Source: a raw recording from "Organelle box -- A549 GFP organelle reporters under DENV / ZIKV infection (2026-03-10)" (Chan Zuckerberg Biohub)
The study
Live human lung adenocarcinoma A549 cells, each well carrying one GFP-tagged organelle marker, were imaged in 3D every 6 h under four conditions: two uninfected wells, one Dengue-virus well and one Zika-virus well. The collection allows organelle appearance to be compared across conditions.

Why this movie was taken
It is an uninfected control field (well B1), one of 32 control fields with this marker, and was not chosen for what it shows. Left panel: GFP-tagged NPM1, a nucleolus marker, as a maximum projection that may not span the cells' whole depth; gamma 0.7, fixed contrast, brightest parts can saturate. Right panel: label-free phase of the same field, one plane, reconstructed from brightfield. Spinning-disk confocal, 0.353 µm per pixel. There are only 4 frames, at 0, 6, 12 and 18 h after the first frame; for infected wells filming began a few hours after virus was added. Cells can move, divide or detach unseen between frames. Bleaching, drift and focus are not corrected. Fields of one well may overlap and are not independent replicates.

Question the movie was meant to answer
Without virus, how do the NPM1 signal, the nuclei and the cells look, and what, if anything, changes over 18 h?

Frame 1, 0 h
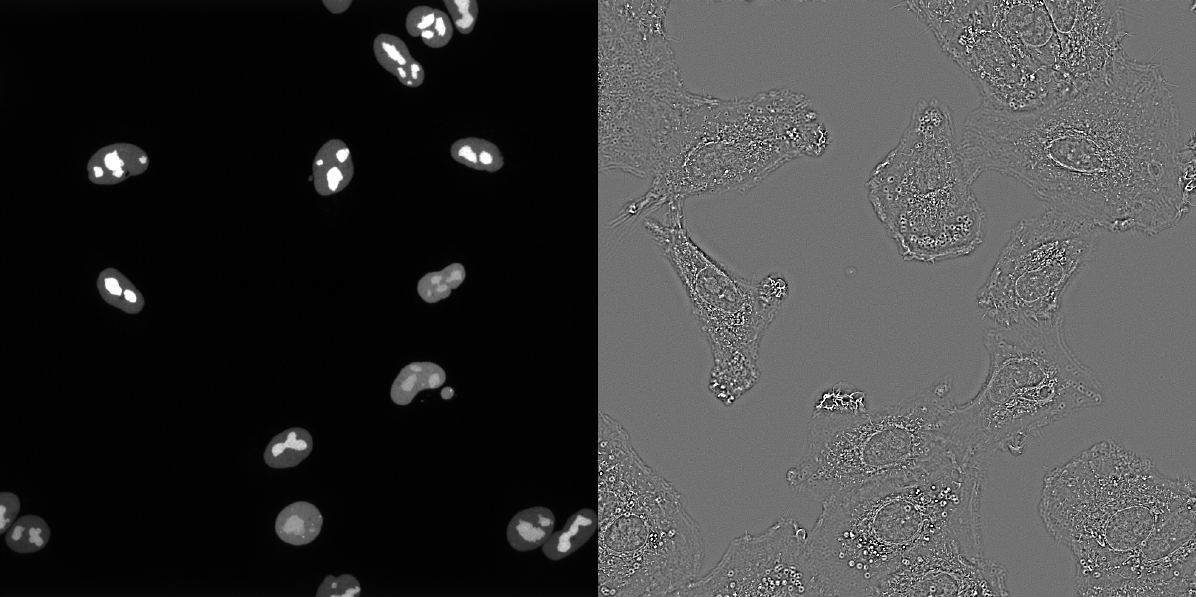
These are A549 lung carcinoma cells, each building ribosomes in its nucleoli. NPM1 forms pentamers that bind rRNA and arginine-rich proteins, and it condenses into the nucleolus's outer granular component, where ribosomal subunits mature. A smaller pool exchanges through the nucleoplasm, so the balance between the two reports nucleolar state: in other work, blocking rRNA synthesis or stressing the cell sends NPM1 into the nucleoplasm, and mitosis disperses it. This uninfected field shows how much these features vary and drift without virus.

At this point the cells look to be in interphase: they are spread and adherent, with gaps between them and granules or vesicles around intact nuclei, and no nucleus shows mitotic dispersal. NPM1 fills one to several nucleoli per nucleus, some compact and others irregular or joined. Cells differ widely: several concentrate NPM1 into saturating nucleoli over dim nucleoplasm, while the lobed, kidney-shaped and round nuclei hold relatively more in the nucleoplasm. That could reflect tag expression, cell-cycle stage or mild stress; one frame cannot say. Beside the kidney-shaped nucleus, a small NPM1-positive body with a bright focus is probably a micronucleus from an earlier missegregation, though a nuclear fragment is possible. Such irregularities therefore exist here without virus.

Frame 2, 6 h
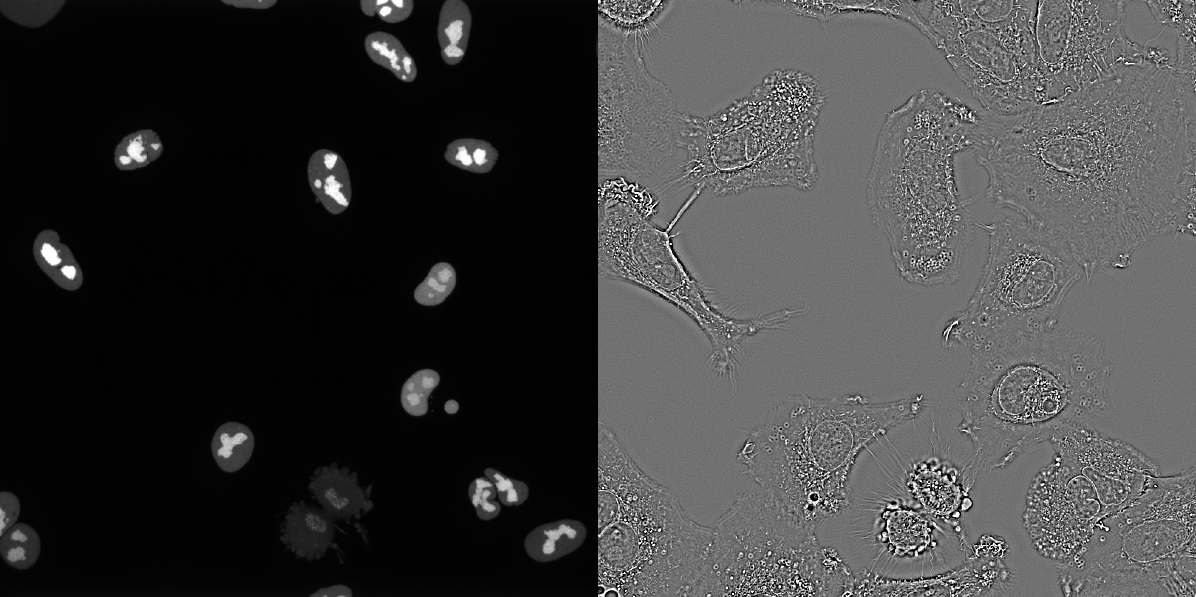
Two cells in view have taken their nucleoli apart for mitosis. At the lower centre, two adjoining rounded daughters, anchored by retraction fibres, hold faint NPM1 throughout their cytoplasm and a brighter patch around each presumed chromosome mass, which fits late anaphase or telophase. At the upper-left corner, a cell cut by the field edge, about 25 µm across, has rounded up on retraction fibres and spreads NPM1 evenly through all of its visible part, with no nucleolus; it is probably in mitosis before anaphase, though its chromosomes are not in view. In other work, mitotic phosphorylation helps release NPM1 from nucleoli (PMC11312075), some NPM1 coats the chromosomes (PMC4032110), and nucleoli re-form as kinase activity falls and import resumes. The round nucleus previously at the lower centre was probably the daughters' mother, so its diffuse NPM1 may reflect approaching division rather than stress.

At the lower right, two small touching nuclei with large irregular nucleoli stand near where one nucleus was; they probably are daughters that have already reassembled nucleoli, though a lobed nucleus is possible.

Interphase cells migrated but kept their nucleolar number and layout. Some nucleoli look slightly dimmer and rougher, which focus or bleaching could explain. The probable micronucleus persists, rounder and farther from its nucleus.

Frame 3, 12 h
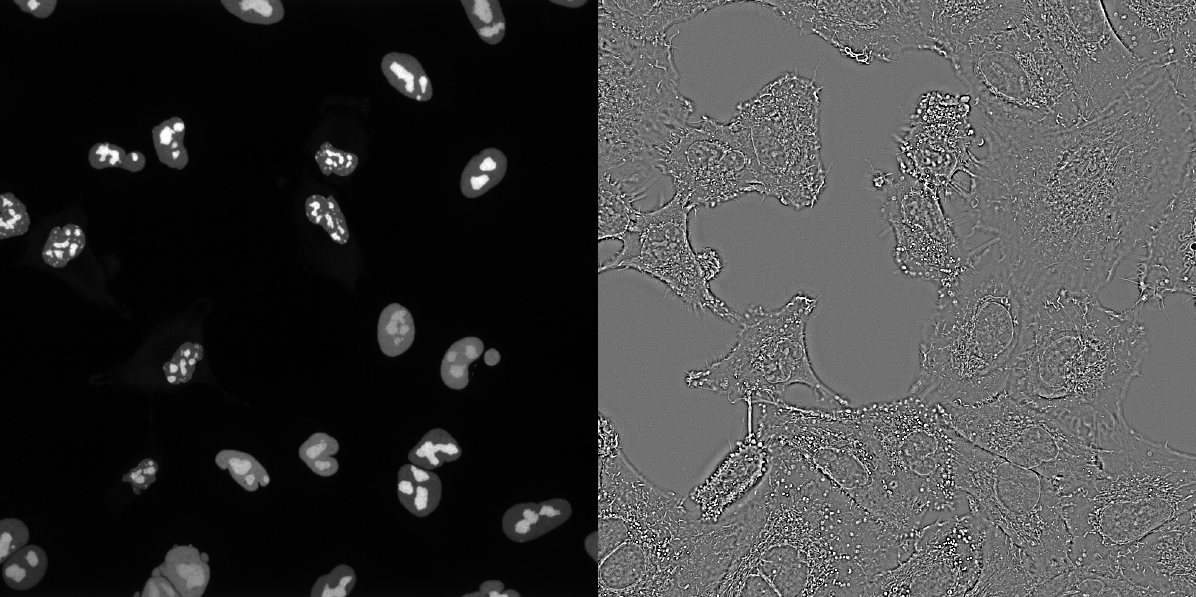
Several cells have probably divided and are rebuilding nucleoli. Three likely daughter pairs hold NPM1 in many small, irregular bodies inside small nuclei, with faint NPM1 still in their cytoplasm. In other work, telophase nuclei re-import NPM1 and form prenucleolar bodies, whose material joins nucleoli around active rDNA and which then fuse. One pair still appears linked by a thin strand containing faint NPM1, perhaps an intercellular bridge. A fourth pair, at the upper left, has fewer bodies, so it may be further along. The divisions themselves fell between frames.

The telophase daughters seen at 6 h probably gave the two notched nuclei nearby, with large nucleoli but still high nucleoplasmic NPM1. That weakens my reading of the mother's diffuse NPM1 as approaching division; an inherited trait now fits better. The lower-right pair have grown from about 105 to 185 µm² each and rounded up but still touch, favouring two nuclei over one lobed nucleus. The probable micronucleus persists beside its still-interphase nucleus and has enlarged from about 4.7 to 5.9 µm across since 0 h, so it probably still imports protein.

At the bottom edge, two large, budded, tightly apposed nuclei with high nucleoplasmic NPM1 have come into view inside what looks like one cell, possibly binucleate.

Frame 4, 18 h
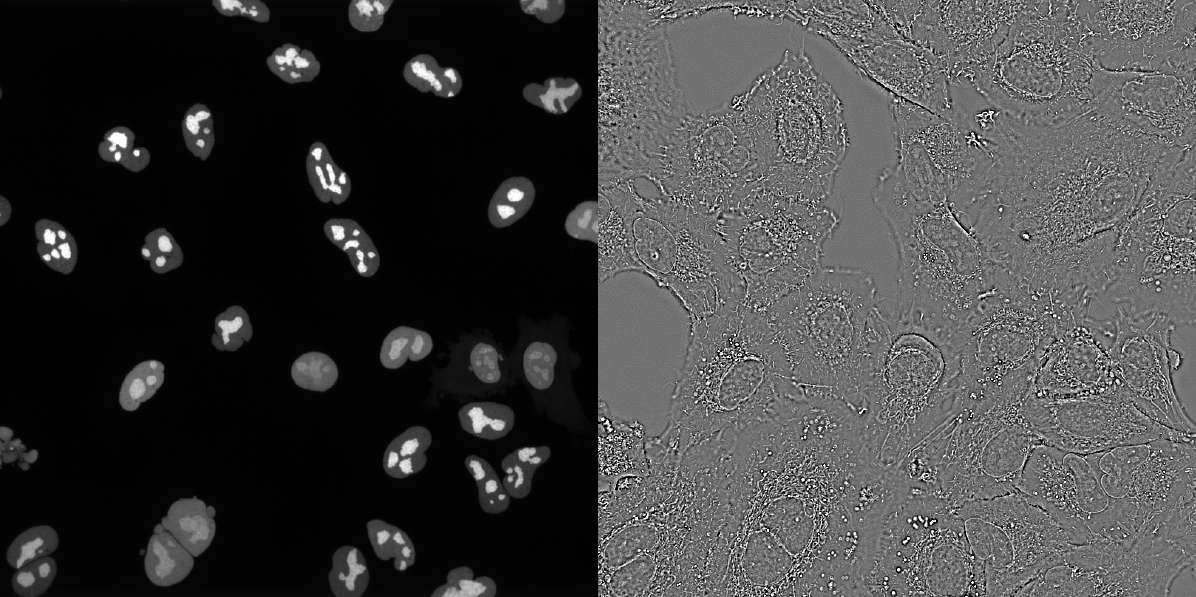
The likely daughter pairs have moved from rebuilding nucleoli to mature interphase. In the upper-centre pair, the many small NPM1 bodies have become fewer, larger, sometimes elongated nucleoli, and cytoplasmic NPM1 has fallen to background, as expected if prenucleolar material joins nucleoli that then fuse and import finishes. The multiplying, spreading cells have also cut the bare substrate from nearly a fifth of the field to about 7%.

The kidney-shaped nucleus and its micronucleus are gone. Two nuclei now lie nearby with several small nucleoli and faint cytoplasmic NPM1, so that cell probably divided unseen. Small NPM1-positive bodies beside one suggest missegregation or blebbing, but tiny specks already lay in the mother nucleus's notch, so they may be carried over; the old micronucleus's fate is unknown. Both keep high nucleoplasmic NPM1, supporting an inherited trait. The formerly touching lower-right nuclei now lie about 30 µm apart, confirming two nuclei. The elongated nucleus near them is gone; two small touching nuclei with similarly low NPM1 and several nucleoli stand near its place, so that cell probably divided too.

A round nucleus, perhaps the earlier oval one or one of the notched daughters, shows weakly contrasted nucleoli inside a thick-edged cell. The kidney-shaped cell had such an edge at 6 h yet was still in interphase at 12 h, so this need not mean approaching mitosis. At the left edge, clustered NPM1 fragments in a granular cell suggest a dying or multi-lobed nucleus. Division and abnormal nuclei thus occur without virus.

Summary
A549 cells concentrate NPM1 in the nucleolar granular component, where it binds rRNA and ribosomal proteins during subunit assembly, while a smaller pool exchanges through the nucleoplasm. At 0 h all cells looked interphase, with one to several nucleoli per nucleus, but differed widely in nucleolar brightness and nucleoplasmic NPM1. At 6 h one cell was caught late in division: its nucleoli were gone and NPM1 was faint throughout two rounded daughters, brighter around the presumed chromosomes. A second rounded cell, cut by the field edge, held evenly dispersed NPM1 and was probably in earlier mitosis. By 12 h several likely daughter pairs carried many small NPM1 bodies and residual cytoplasmic NPM1, fitting nucleolar reassembly. By 18 h the upper-centre pair had fewer, larger nucleoli and only background cytoplasmic signal, consistent with fusion and completed import. The kidney-shaped nucleus and an elongated lower-right nucleus had by then probably each given two daughters. Visible nuclei rose from about 17 to about 33, by division and perhaps migration into the field, while bare substrate fell from roughly 40% to 7%.

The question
Partly answered. Without virus, most cells keep intact nuclei, bright nucleoli and adherent, spread bodies in all four frames. The main change is proliferation: mitotic dispersal of NPM1 at 6 h, many-bodied daughter nuclei at 12 h and consolidation by 18 h. Lobed nuclei, a probable micronucleus (0 to 12 h), high nucleoplasmic NPM1 and one fragmented nucleus (18 h) also occur, so none alone indicates infection. Two other control fields likewise show mitotic dispersal and nuclei with weakly contrasted nucleoli. I see no field-wide shift of NPM1 out of nucleoli: typical nucleolar contrast over nucleoplasm stayed similar. Saturation, uncorrected bleaching and focus prevent reliable intensity trends, 6 h gaps make lineages inferred, and one field cannot give frequencies or an infected comparison.

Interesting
1. Some cells keep high nucleoplasmic NPM1 with dimmer nucleoli (contrast about 2, against 4 to 7 in most others), and their probable daughters do too (0 to 18 h). Their total projected NPM1 signal is about the same as their neighbours', which argues against high tag expression, though saturation hides some signal in the bright nucleoli. Weaker partitioning, perhaps from low rRNA synthesis or altered tagged protein, may fit better. Moderately sure of the pattern, unsure of cause. Test: unsaturated lineage imaging, nascent-rRNA labelling, FRAP and endogenous NPM1 staining.

2. The probable micronucleus kept its NPM1 for at least 12 h and grew from about 4.7 to 5.9 µm across, although micronuclei often rupture in other work (PMC8080619), so import probably persists in it. Small NPM1-positive bodies appeared beside one probable daughter at 18 h; missegregation may recur in this lineage, but tiny specks already lay beside the mother nucleus. Fairly sure of the bodies, unsure of their origin. Test: frequent imaging with DNA and lamin markers, plus rDNA FISH.

3. At the bottom, large, tightly apposed, budded nuclei with high nucleoplasmic NPM1 were partly in view at 12 h and fully at 18 h, about 260 µm² each against about 180 µm² for typical nuclei, inside one shared collar of organelles. A second pair at the lower left stayed pressed together for all 18 h. Failed cytokinesis or polyploidy could explain either; low to moderate confidence, since touching neighbours remain possible. Test: membrane label, DNA content and earlier tracking.

